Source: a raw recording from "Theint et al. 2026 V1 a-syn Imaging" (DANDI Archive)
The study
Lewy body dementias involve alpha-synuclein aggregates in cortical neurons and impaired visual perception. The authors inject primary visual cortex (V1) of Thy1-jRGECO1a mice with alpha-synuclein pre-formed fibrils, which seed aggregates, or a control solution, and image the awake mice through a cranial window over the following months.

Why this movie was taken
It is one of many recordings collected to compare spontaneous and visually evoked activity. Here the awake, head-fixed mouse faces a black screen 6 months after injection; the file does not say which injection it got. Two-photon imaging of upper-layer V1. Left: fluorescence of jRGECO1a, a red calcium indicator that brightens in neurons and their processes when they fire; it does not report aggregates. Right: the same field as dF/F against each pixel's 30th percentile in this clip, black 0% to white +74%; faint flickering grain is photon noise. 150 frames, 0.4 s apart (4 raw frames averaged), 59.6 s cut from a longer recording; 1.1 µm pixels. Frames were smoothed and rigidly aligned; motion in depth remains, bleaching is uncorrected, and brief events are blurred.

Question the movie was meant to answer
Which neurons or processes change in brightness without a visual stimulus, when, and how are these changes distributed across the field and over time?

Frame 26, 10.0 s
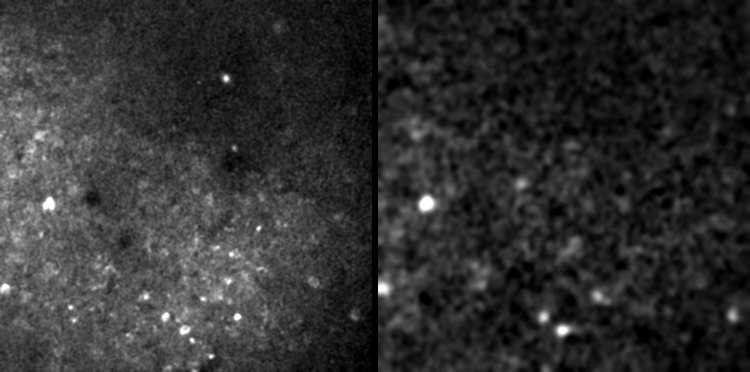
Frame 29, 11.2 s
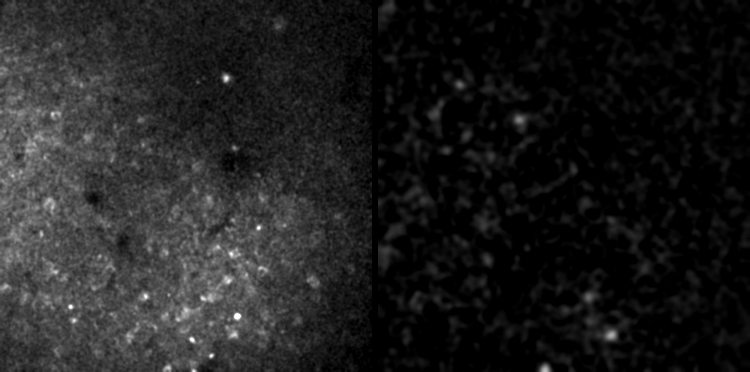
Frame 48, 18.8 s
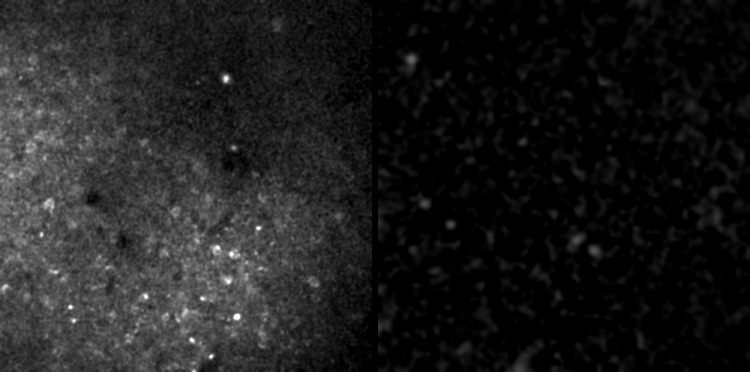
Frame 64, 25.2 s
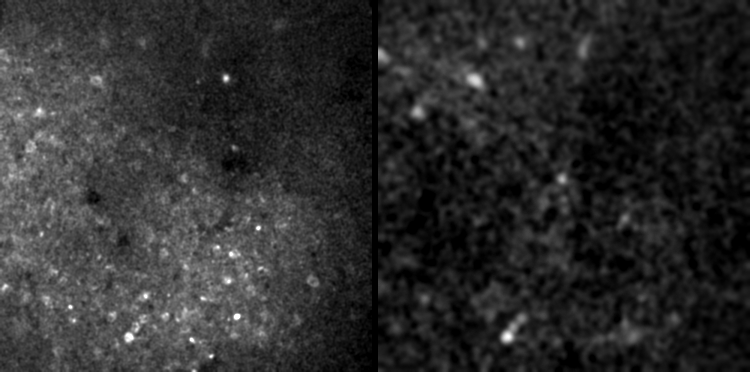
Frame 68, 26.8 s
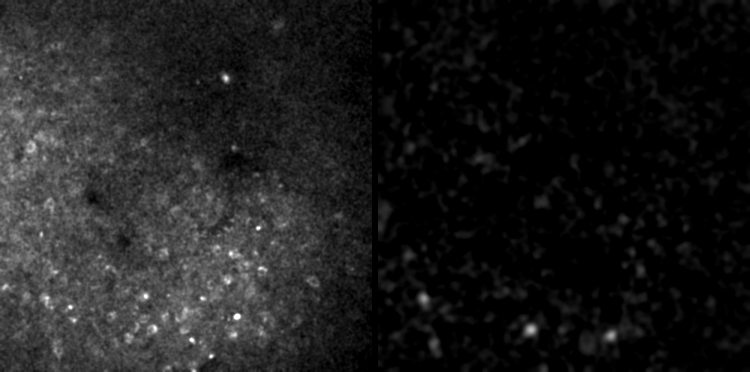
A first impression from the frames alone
The same spatially scattered four-cell group lights up together three times in a minute. Seen: at 10.0, 37.2 and 57.6 s the left-vessel soma, both members of one lower pair, and the far-edge soma are raised in the same frame, at matching positions each time. The intervals are about 27 and 20 s. The far-edge cell also accompanies the left-vessel cell at 50.8 s, without a clear lower pair. The notes describe these cells separately and never link them. Established: recurring spontaneous ensembles are known in V1. Inference: this may be a reactivated assembly, or simply the most excitable cells crossing threshold at large shared inputs, since neuropil is about 8 to 12% above baseline each time. A repeated depth shift that brings the same cells into focus is a serious alternative, because two of the three events lie near tissue shifts. The saturated left-vessel response is hard to explain by focus alone.

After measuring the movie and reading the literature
Scattered V1 cells fire together, again and again
In an awake mouse facing a black screen, a few scattered visual-cortex neurons lit up together in three short bursts within one minute, far more often than independent firing would give, but a shared drive that reaches many cells could explain it, as is already known for this brain area.

Two tests came first against the stronger reading. A null in which each cell has its own coupling to the rest of the population can reproduce the joint firing of B1, B2 and C (p=0.083 to 0.31 with three principal components). And the same cells could not be sought elsewhere, because the mouse's other movies show other fields. So the co-firing stands, but a private assembly is not shown.

What is seen: four somata, a bright left cell (A), a lower pair (B1, B2) and a ring-shaped cell at the right edge (C), rise together in 4 of 150 frames, 24, 26, 94 and 145. The first reader missed frame 24. Since it precedes 26 by 0.8 s, this is three independent epochs. Raw traces agree with corrected ones. At 50.8 s only A and C respond clearly.

Independent firing does not give this. Circularly shifted trains reach three four-cell epochs with p=2e-5. A shuffle keeping each cell's rate and each frame's activity gives 0.11 joint B1-B2-C frames against four, and the best triple anywhere beats shuffles, so picking by eye is not the reason.

Focus does not explain it. The texture score sees the clip's slow drift and places the joint frames at both ends of it. Of 23 static bright spots, none brightens in three of the four frames. Single spots do jump once, and texture is unusual at frame 94, so some movement may accompany an event. The background rise may be partly optical, since vessel lumen brightens too. Averaging blurs order within 0.4 s but cannot create the rises.

What is inferred: brief shared input recruits strongly coupled cells. Joint frames are among the busiest of the clip and B1, B2 and C are among the most coupled cells. Yet of 16 frames with at least six other active cells, only 4 are joint and 8 contain none of the three. Residual correlations hint at grouping beyond a common drive, which the graded null leaves open. A joins loosely, other cells join too, and each of the four has events outside the group. The origin of the input, movement or arousal included, is untested.

Recurring triples appear in two of three testable other movies, depending on threshold, and not in the third.

Recurring spontaneous ensembles in awake mouse V1 are established (PMC8376248), as is graded network coupling (PMC6557841). What is left is one further instance. The injection is unknown, so alpha-synuclein cannot be discussed, and the source paper could not be opened. A hint of repeats 0.8 s apart rests on three packets and a lag chosen afterwards.

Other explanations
1. Graded, cell-specific coupling to a shared drive, without a distinct assembly: about 55%, included in the 85% above. Not rejected for B1-B2-C; only the simple version (cell rate x frame activity) is rejected.
2. Movement, whisking or arousal as the source of that drive: compatible with 1 and with an assembly; no behaviour in the record, so the test cannot be run.
3. Depth shift refocusing the cells: about 3%. The texture score detects slow drift (-0.44 to +0.44) and the joint frames sit at both ends of it (-0.35, -0.33, +0.32, +0.50). Of 23 static bright spots 0 brighten by over 25% in at least 3 of 4 joint frames; median ratio 0.95 to 1.05. Against me: one spot averages over 1.25, one near spot reaches 1.59 once, hand-picked s6 rose 0.30 at frame 24, and texture correlation is low at 94 (3rd percentile), so brief motion may accompany one event.
4. Gain flicker: about 1% for the cell events. Vessel lumen brightens 5 to 17% at joint frames and follows the global signal (r 0.36, 0.57), so the 6 to 11% background rise is not cleanly neuropil activity.
5. Chance or selection by eye: under 1%.
6. Processing: excerpting 59.6 s makes three epochs the whole sample; 4-frame averaging hides order within 0.4 s, so 'together' means within 0.4 s. Averaging, 1 px smoothing and rigid alignment cannot by themselves raise separate distant somata by 30 to 80%. B1 and B2, 24 px apart, could share some out-of-focus light, but each has events without the other (B1 at 31, 77).
7. Alpha-synuclein effect: cannot be assessed, injection unknown.

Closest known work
Nearest: PMC8376248 (opened, passages read), Long-term stability of cortical ensembles: awake mouse V1 layer 2/3, spontaneous activity before a static screen, recurring ensembles above shuffles, some lasting weeks. Same: recurring spontaneous groups spread over the field. Differs: GCaMP6, blue screen, 5-min sessions, tracking over days. Left as new: only this instance, in a Thy1-jRGECO1a mouse of unknown injection.
PMC6557841 (opened, passages read): awake V1 pyramidal cells range from weakly to strongly network-coupled in spontaneous activity. Same: fits coupled B1, B2, C and weakly coupled A. Differs: pairwise correlations, not repeated groups.
PMC8643497 (opened, passages read): alpha-synuclein fibril mice, somatosensory cortex, pairwise correlation raised during whisking, not at rest. Differs: area, striatal seeding, indicator; no recurring groups in the passages read.
PMC9197391, PMC11015011: abstracts only.

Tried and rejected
- Focus, in-plane motion and static spots as cause: not supported.
- Independent firing, by-eye selection: rejected.
- My own reading that the group exceeds shared drive: came out unproven for B1-B2-C under graded coupling, so withdrawn as a conclusion.
- Same cells in other movies: different fields, not testable.
- First automatic ROI for A was 5.8 px off; replaced by a manual ROI with its own onset rule, a choice made after seeing the data.
- A closed four-cell group: over-read; other cells join and A is often on alone.

